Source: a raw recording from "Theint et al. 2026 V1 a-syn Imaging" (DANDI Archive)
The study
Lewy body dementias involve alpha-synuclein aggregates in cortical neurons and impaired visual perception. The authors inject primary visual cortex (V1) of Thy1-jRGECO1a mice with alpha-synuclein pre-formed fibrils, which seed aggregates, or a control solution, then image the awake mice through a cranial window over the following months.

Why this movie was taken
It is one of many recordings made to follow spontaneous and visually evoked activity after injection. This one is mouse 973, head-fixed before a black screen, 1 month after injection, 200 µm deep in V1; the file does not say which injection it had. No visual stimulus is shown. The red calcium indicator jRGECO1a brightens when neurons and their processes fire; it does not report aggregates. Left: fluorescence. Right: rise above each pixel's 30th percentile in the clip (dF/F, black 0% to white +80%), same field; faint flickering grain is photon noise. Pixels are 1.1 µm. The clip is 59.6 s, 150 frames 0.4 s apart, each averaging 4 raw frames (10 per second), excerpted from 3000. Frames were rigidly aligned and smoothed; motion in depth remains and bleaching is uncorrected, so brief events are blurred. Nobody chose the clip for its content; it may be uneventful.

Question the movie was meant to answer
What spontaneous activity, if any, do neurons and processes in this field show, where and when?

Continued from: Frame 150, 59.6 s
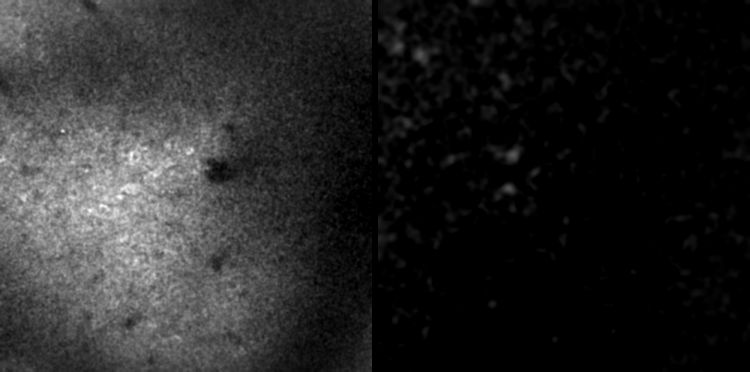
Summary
Layer 2/3 pyramidal neurons, the probable cells here, integrate local and long-range synaptic input. Their spikes admit calcium, which jRGECO1a reports as brightening that halves in about 0.11-0.18 s in V1 of these Thy1 lines (PMC6181368); neuropil signal pools many dendrites and axons. In this awake mouse, firing was mostly sparse and passed from cell to cell. Several somata flared from 0.4 s, and one fired strongly at 5.6 s before a lull that bottomed at 11.2 s. Two central neurons then fired at 11.6 s. About ten cells brightened together at 18.4 s, and one central neuron outlasted them, still strong at 20.4 s. Wider recruitment recurred around 34.8-36.0, 40.8-41.6 and 50.4 s, each time with a different mix of cells, then broke into individual time courses. The largest transient, above +120%, came from a neuron above the large gap at 41.6-42.0 s. A far-left neuron was active in separate episodes from 4.4 to 56.4 s, and far more often after 34 s. Neuropil ranged from about 13% below to 19% above baseline, sometimes with few active somata. The clip ended with two weak central cells. Many one-frame losses fit calcium clearance; steady bright spots and dark profiles kept their contrast, so depth motion was probably small, though not excluded.

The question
The movie answers the question partly. It clearly shows spontaneous somatic activity: scattered neurons brighten separately, mainly in the left, central and lower field, at 5.6, 11.6, 30.4, 53.2 and 56.4 s among others. Several also become active together, most convincingly at 18.4 s, with further examples at 34.8, 40.8-41.6 and 50.4 s. The dim right side shows little, but its weak signal limits detection. Neuropil fluctuates broadly, but the vessel-like gap changes by a similar fraction, so a common brightness change or tilt cannot be separated from synaptic drive. Activity in individual processes is only suggested, by the faint line at 18.8 s and the beaded trail at 50.4 s. Spike counts, true silence and any effect of alpha-synuclein cannot be judged.

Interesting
The far-left neuron is active in about one frame in eight before 34 s and in about half of those after. It fires before the events of 18.4, 34.8, 41.2 and 50.4 s, but also alone at 13.6 and 44.0-44.8 s. It may have unusually strong drive or excitability. I am confident that it is active, but not that it is hyperactive or leads the network; the tissue texture also shifts slightly near 35 s. Compare event rates across the full 3000 frames and with control mice, using a calcium-insensitive reference fluorophore to exclude motion.

Neuropil and somatic activity separate: neuropil rises broadly at 48.0 s with few active somata, whereas single cells fire at 30.4 and 34.0 s with neuropil flat or low. In mouse V1 generally, neuropil is more coherent across the field than cell firing is, as if cells filter out much of a shared signal (PMC5519560). Confidence here is low to moderate because motion and brightness are uncorrected. Rapid volumetric imaging with pupil and running records, plus an axonal sensor, would test it.

A tiny upper-left spot stays about 1.7 times as bright as its surroundings from 0.0 to 59.6 s while somata change around it. A likely identity is jRGECO1a trapped in lysosomes, known for this indicator (PMC4846379) and in Thy1 lines (PMC6181368); lipofuscin is an alternative, and nothing identifies it as alpha-synuclein. Confidence in its steadiness is high, in its identity low to moderate. Spectral imaging, LAMP-1 and phospho-synuclein staining could identify it.

